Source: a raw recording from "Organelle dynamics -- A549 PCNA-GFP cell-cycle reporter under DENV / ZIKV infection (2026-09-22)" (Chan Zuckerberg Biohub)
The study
Live A549 human lung adenocarcinoma cells, endogenously tagged with PCNA-GFP, were left uninfected (well C2) or infected with dengue virus (C3) or Zika virus (C4), both at MOI 5, and imaged in 3D on a combined label-free and light-sheet microscope. Seeding was 70,000 cells per well.

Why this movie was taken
It is one of 28 fields from the Zika well, part of a collection comparing cells in the three conditions over time. Fields of one well can overlap, so they are not independent replicates, and nobody chose this one for what it shows. Left panel: PCNA-GFP (white), a cell-cycle reporter that marks DNA replication foci in S phase. Right panel: label-free phase of the same field, one plane. No channel reports which cells are infected. 91 frames, 30 min apart, from 3 h to 48 h after infection; 0.227 µm per pixel. Fluorescence is a projection that may not span the cells' whole depth, shown with gamma 0.55 and fixed contrast; the brightest parts can saturate. Bleaching, drift and focus are uncorrected.

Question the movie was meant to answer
How, if at all, do the PCNA signal, cell-cycle progression and cell and nuclear appearance change over time in a culture exposed to Zika virus?

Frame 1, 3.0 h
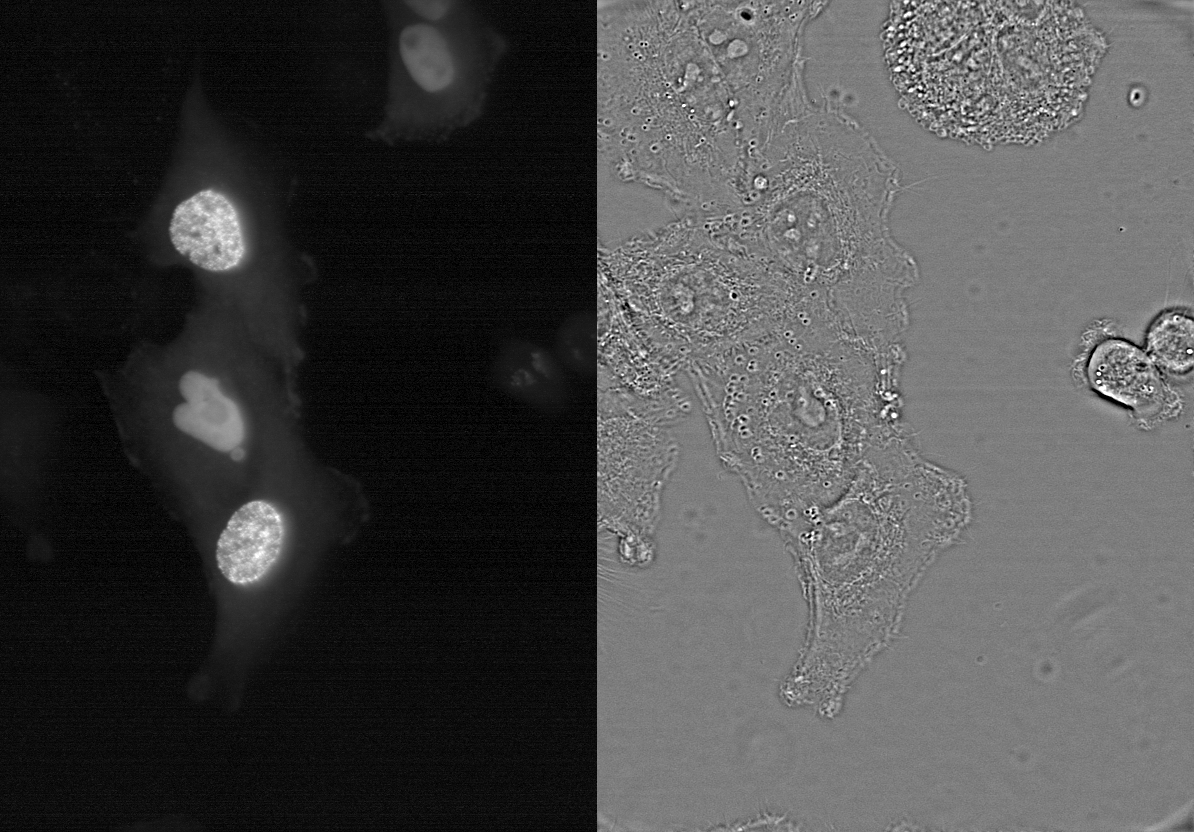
PCNA is the sliding clamp that holds DNA polymerases on replicating DNA, so endogenous PCNA-GFP reports where and when a cell copies its genome. It is known to be diffuse in G1 and G2 nuclei, to gather into foci in S phase, and to disperse through the cell at mitosis. Zika virus, by contrast, copies its RNA on remodelled ER membranes in the cytoplasm. The movie can therefore test whether exposed cells keep entering S phase and dividing, or stall, change shape and die.

At 3 h the culture is cycling asynchronously. Two nuclei in the central group are in S phase, probably early to mid, because dense PCNA foci fill the nucleoplasm and spare the nucleoli. The cell between them has smooth PCNA, so it is in G1 or G2; its nucleus is lobed with a small attached bleb or micronucleus, a common irregularity in cancer cells. The granular cell at the upper edge is also non-replicating. Several flat neighbours show nucleoli in phase but almost no PCNA-GFP, so they probably express little or no tagged protein. The paired round cells at the far side may be daughters finishing division, though dying cells could look similar. Little viral effect is expected this early, and infection is not reported.

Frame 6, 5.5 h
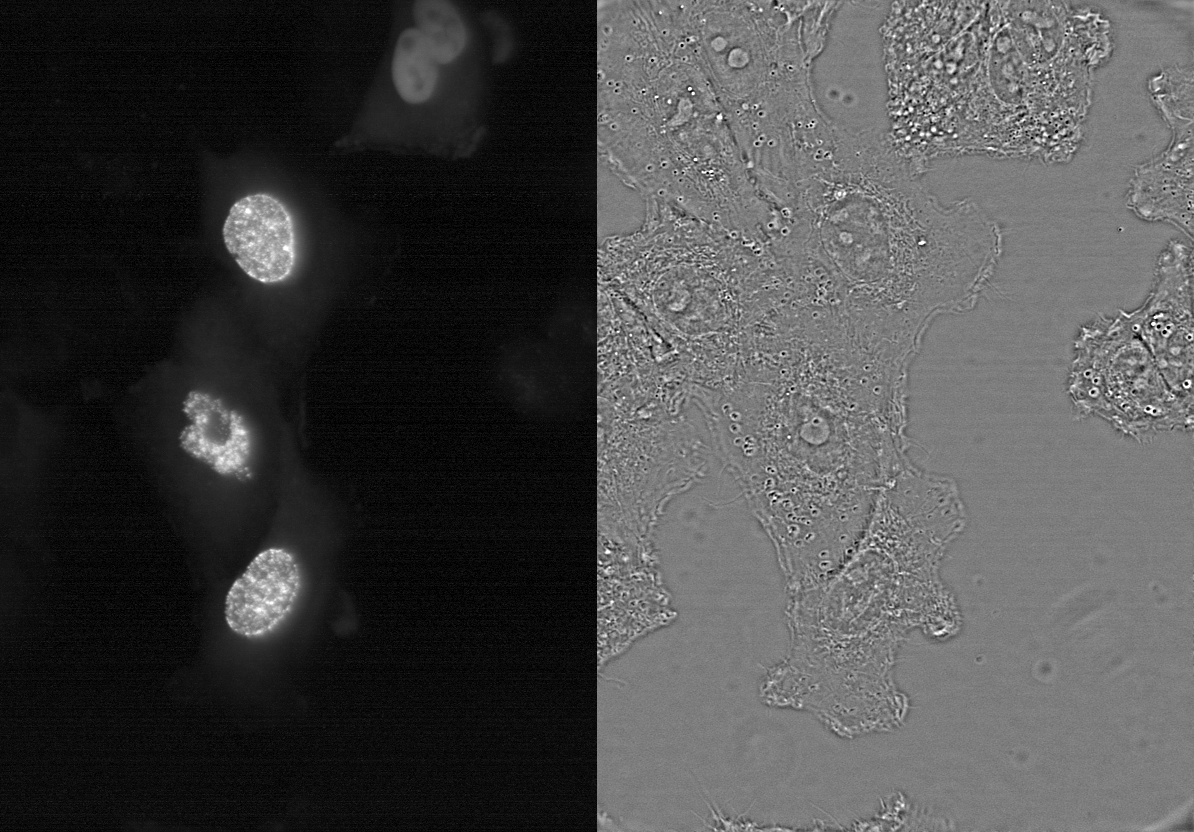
The lobed central cell crosses from G1 into S phase. Its PCNA stays smooth through 4.5 h, then by 5.0 h gathers into many bright foci with dark gaps between them, leaving the nucleolus clear. This settles the earlier G1-or-G2 question in favour of G1. The switch within one 30 min interval fits synchronized origin firing, when clamps from the soluble pool are loaded onto new forks; the haze in its nucleus and cytoplasm falls as the foci appear. Small foci also reach the attached bleb, so it probably contains replicating DNA. PCNA also gathers at DNA repair sites, but foci this widespread favour replication.

Its two neighbours remain in S phase, with brighter spots and a more marked nuclear rim, perhaps moving toward mid S. The paired round cells flatten and spread with visible nucleoli, supporting recent daughters rather than dying cells. So S-phase entry still works in this exposed culture at 5 h, though this cell's infection status is unknown.

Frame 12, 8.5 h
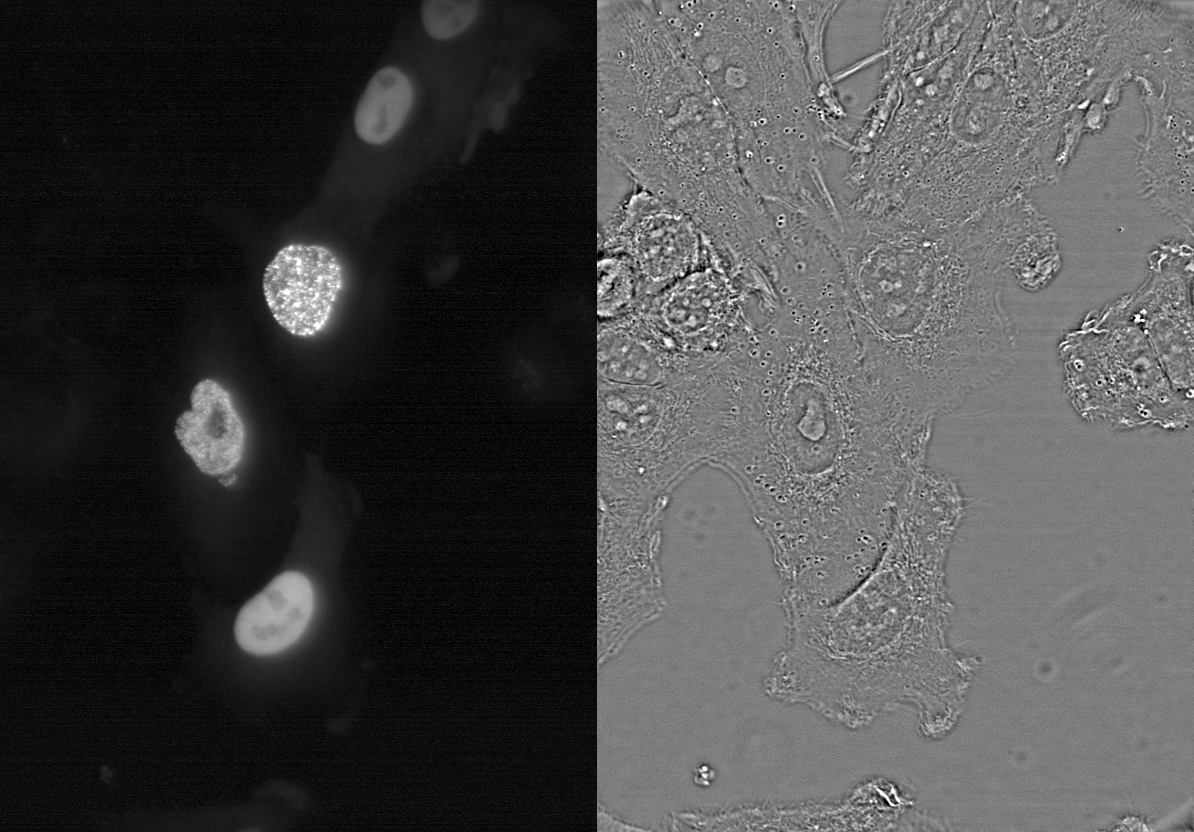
The lowest of the three central cells finishes replicating its genome and enters G2. By 6.5 h its PCNA has gathered into fewer, brighter clusters, as expected in late S, when compact heterochromatin is copied. At 7.0 h only scattered foci remain over a rising smooth signal, and from 7.5 h PCNA is diffuse and spares only the nucleoli. The last forks have probably terminated and their clamps been unloaded, in other cells largely by ATAD5-RFC, returning PCNA to the soluble pool.

The upper neighbour stays in S, its foci sharper and coarser by 8.0-8.5 h. The lobed cell's foci become finer and more even, consistent with early S.

To the left, a cell with almost no PCNA-GFP rounds up at 7.0 h and is two cells by 7.5 h, so mitosis still works here. The upper granular "cell" is probably two: its smooth nuclei move apart as the cytoplasm flattens. Replication and division continue, with no clear viral effect yet.

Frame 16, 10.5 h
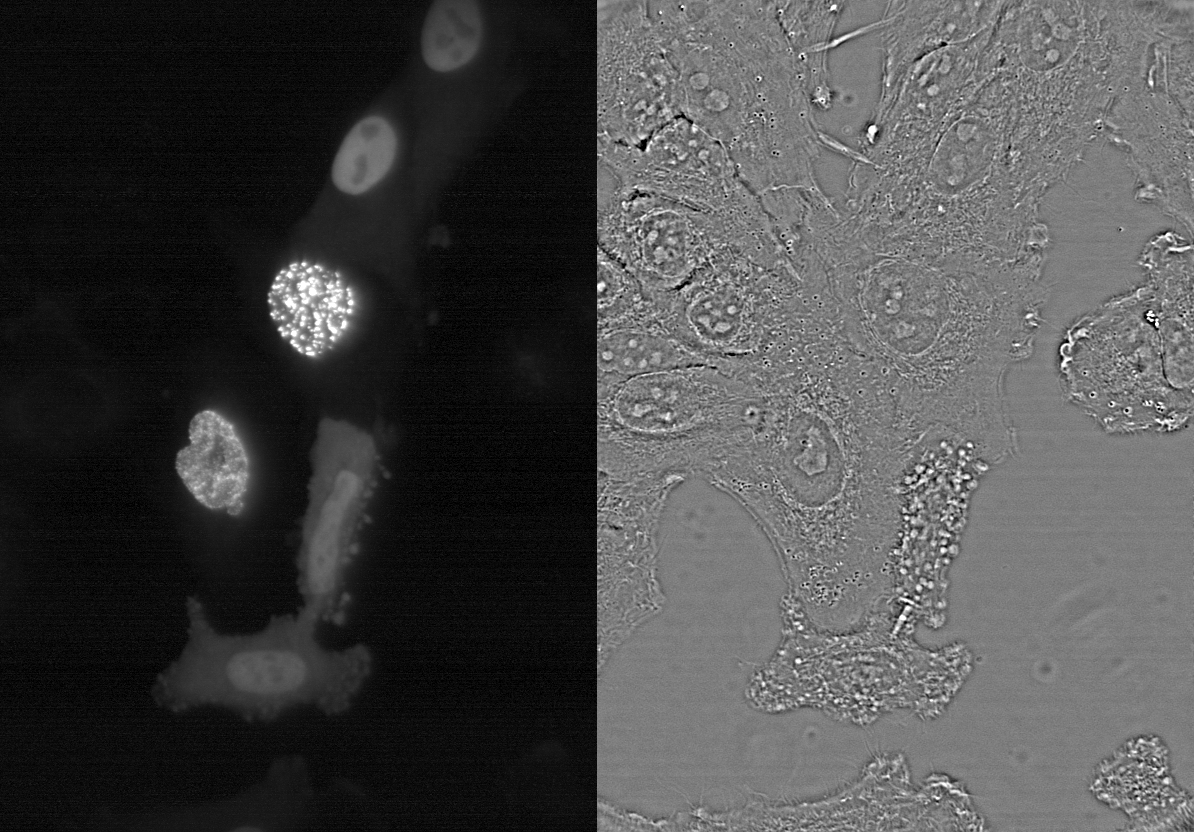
The lowest central cell passes from G2 through mitosis, completing the S-to-division sequence in one tracked cell. Its PCNA stays nuclear at 9.0 h. By 9.5 h the nuclear envelope has broken down: PCNA fills the rounded cell except for a faint darker band, probably the metaphase plate, while retraction fibres hold the cell to its old footprint. G2 therefore lasted roughly 2 h. By 10.0 h there are two blebbing daughters, and by 10.5 h both regain PCNA-enriched nuclei, showing that envelopes have re-formed and import has resumed. They remain joined by a thin bridge, probably the midbody. The blebs fit cortical contractility during mitotic exit and respreading rather than death.

The upper neighbour's foci become fewer, larger and brighter, consistent with mid-to-late S; the lobed cell is still replicating. At the upper left, a PCNA-GFP-poor cell rounds up with a probable metaphase plate at 9.5 h, then flattens again, apparently as two daughters. No mitotic block is evident here, though infection remains unknown.

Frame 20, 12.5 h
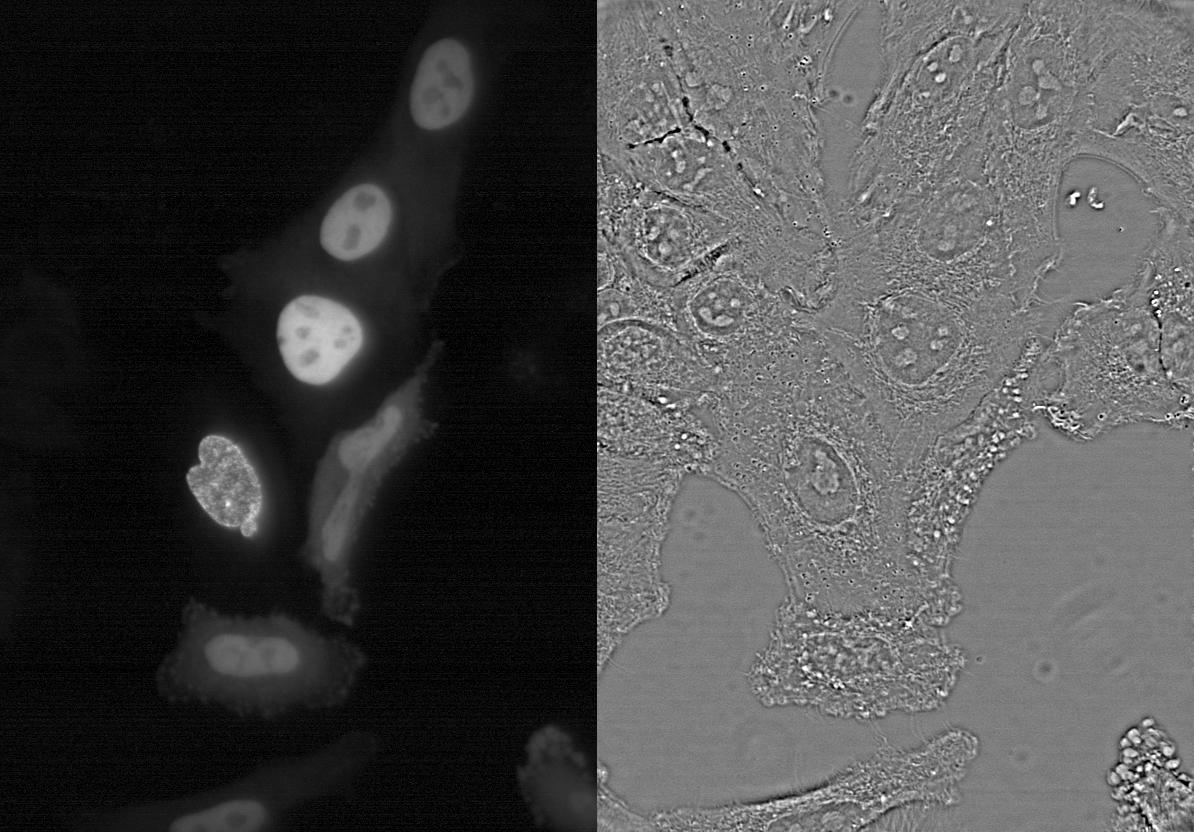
The upper central cell finishes copying its genome and enters G2. Its large late-S PCNA foci fill the nucleus at 10.5 h, thin to a few spots over a smooth signal by 11.0 h, and are gone by 11.5 h, leaving only nucleoli dark. The brighter nucleoplasm fits clamps unloaded from finished forks rejoining the soluble pool. The lobed cell remains in S phase after about 7.5 h; its finer foci, clearer nuclear rim and a few brighter internal spots suggest mid S, with replication shifting toward peripheral heterochromatin.

The two daughters remain separate but recover differently: one broadens beneath the group, while its sister elongates along its neighbours, its nucleus stretched with it. The rod between them is no longer evident at 12.5 h, so abscission may have occurred.

At the left edge, a PCNA-GFP-poor cell rounds up with a probable metaphase plate at 12.0 h and appears as two granular daughters by 12.5 h. A blebbing cell in the lower corner could be leaving mitosis or dying. Cycling continues, without a clear viral effect.

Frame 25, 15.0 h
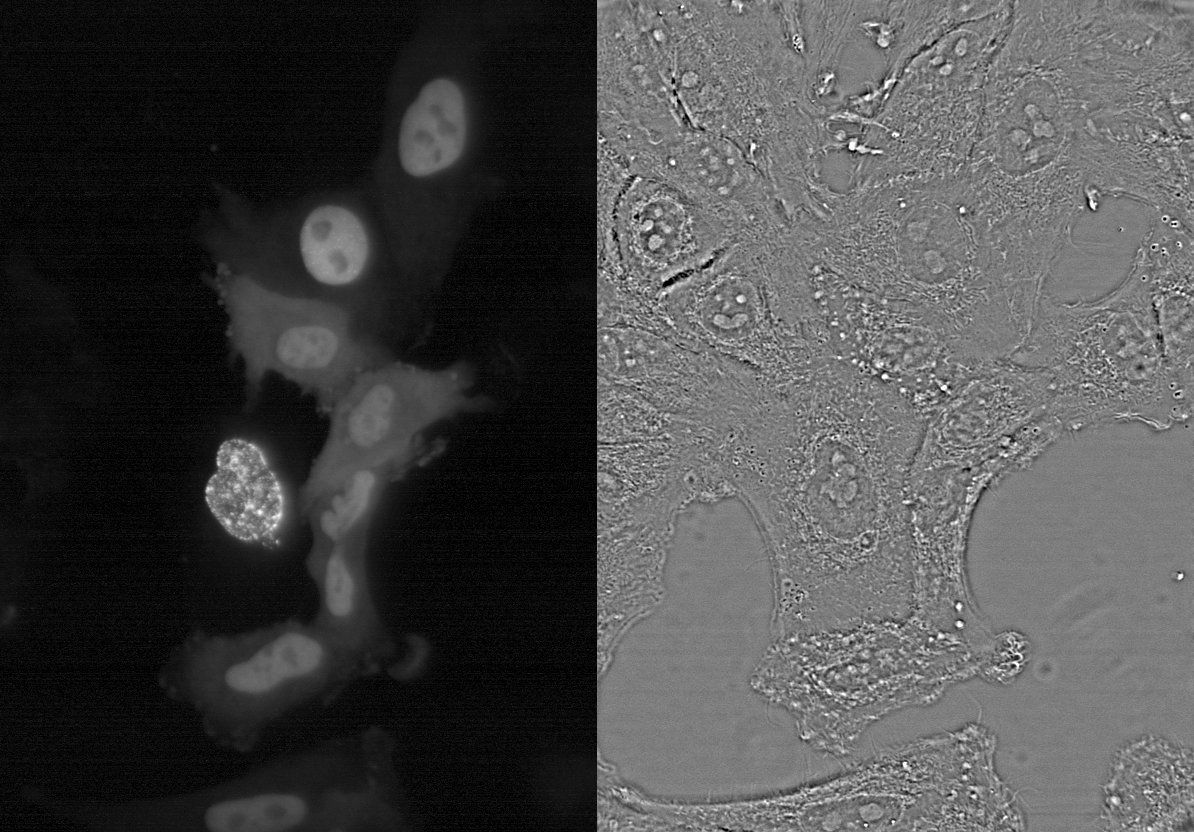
The upper central cell completes mitosis after about 2 to 2.5 h in G2. PCNA is nuclear at 13.5 h, then fills the rounded cell by 14.0 h as its envelope breaks down, with a faint darker patch probably marking condensed chromosomes. Two spreading daughters appear by 14.5 h without clear nuclear PCNA enrichment; by 15.0 h both have PCNA-enriched nuclei, so envelopes and import have recovered.

The lobed cell, now about 10 h into S phase, gathers PCNA into fewer, larger, brighter foci, consistent with mid-to-late S and slow but advancing replication.

The elongated earlier daughter now shows two nuclear bodies, so "stretched nucleus" may be too simple: a constricted or fragmented nucleus, or a segregation error, is possible. Its sister still makes transient large blebs. The blebbing corner cell flattens and respreads, favouring mitotic exit over death. Division still succeeds; linking the nuclear irregularity to Zika would be speculative.

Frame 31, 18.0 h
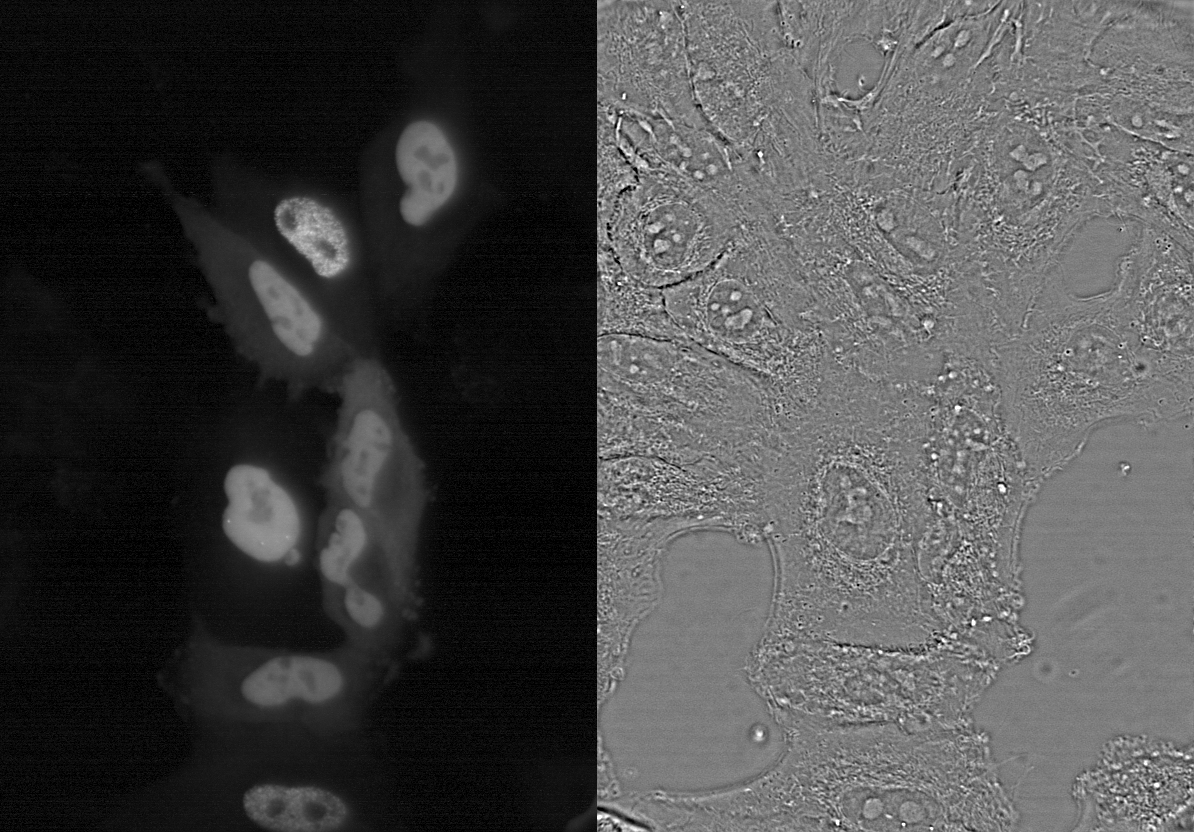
The lobed central cell finishes copying its genome and passes into G2, so its long S phase was slow rather than stalled. Its PCNA gathers into coarse, bright clusters by 16.0 h, thins to scattered, largely peripheral foci over a rising smooth signal by 16.5 h, and is almost wholly diffuse by 17.0 h. S phase therefore lasted about 12 h. The few pinpoints left at 18.0 h could be the last forks or repair sites; the small attached bleb still holds PCNA.

Two more cells enter S phase almost together. The upper cell's smooth PCNA becomes bright foci between 15.0 and 15.5 h, then a finer, denser pattern. The lower-edge nucleus, still smooth at 14.5 h, is full of fine foci by 15.5 h and keeps them, so it too is replicating.

The recent daughters enlarge their nuclei with smooth PCNA, consistent with G1; one makes a large bleb at 15.5 h but respreads. A small patch of cytoplasm with less PCNA now lies beside its nucleus, where packed organelles may exclude the soluble protein. The elongated daughter's two nuclear bodies persist, favouring a lasting nuclear abnormality over transient stretching. S-phase entry and completion both continue, without a clear viral effect.

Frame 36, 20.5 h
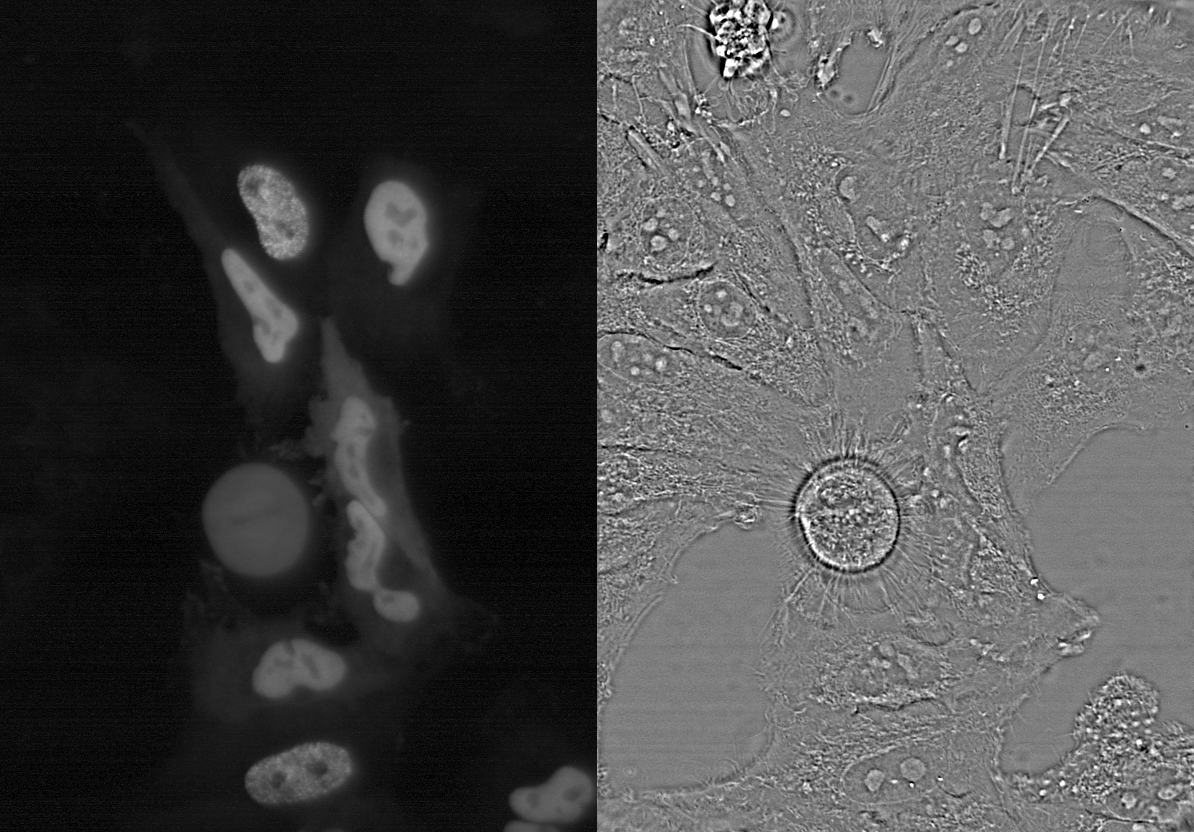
The lobed central cell enters mitosis after about 3 to 3.5 h in G2, so its slow, roughly 12 h S phase did not prevent mitotic entry. The last PCNA pinpoints clear by about 19.0 h, fitting completion of late forks or repair. PCNA stays nuclear at 20.0 h, then by 20.5 h fills a rounded cell anchored by radiating retraction fibres, so its envelope has broken down. The thin dark band is probably the metaphase plate; whether chromosomes from the attached bleb joined it is unresolved.

The upper and lower-edge cells keep fine PCNA foci and remain in S, while the recent daughters stay smooth, consistent with G1. In the elongated daughter, the two nuclear bodies appear joined by a narrow neck, favouring one constricted nucleus over separate fragments.

At the upper edge, a PCNA-GFP-poor cell appears by 18.5 h, tightly rounded and heavily blebbed, and stays so for 2 h. That persistence suggests death more than mitotic exit, but one cell cannot implicate Zika.

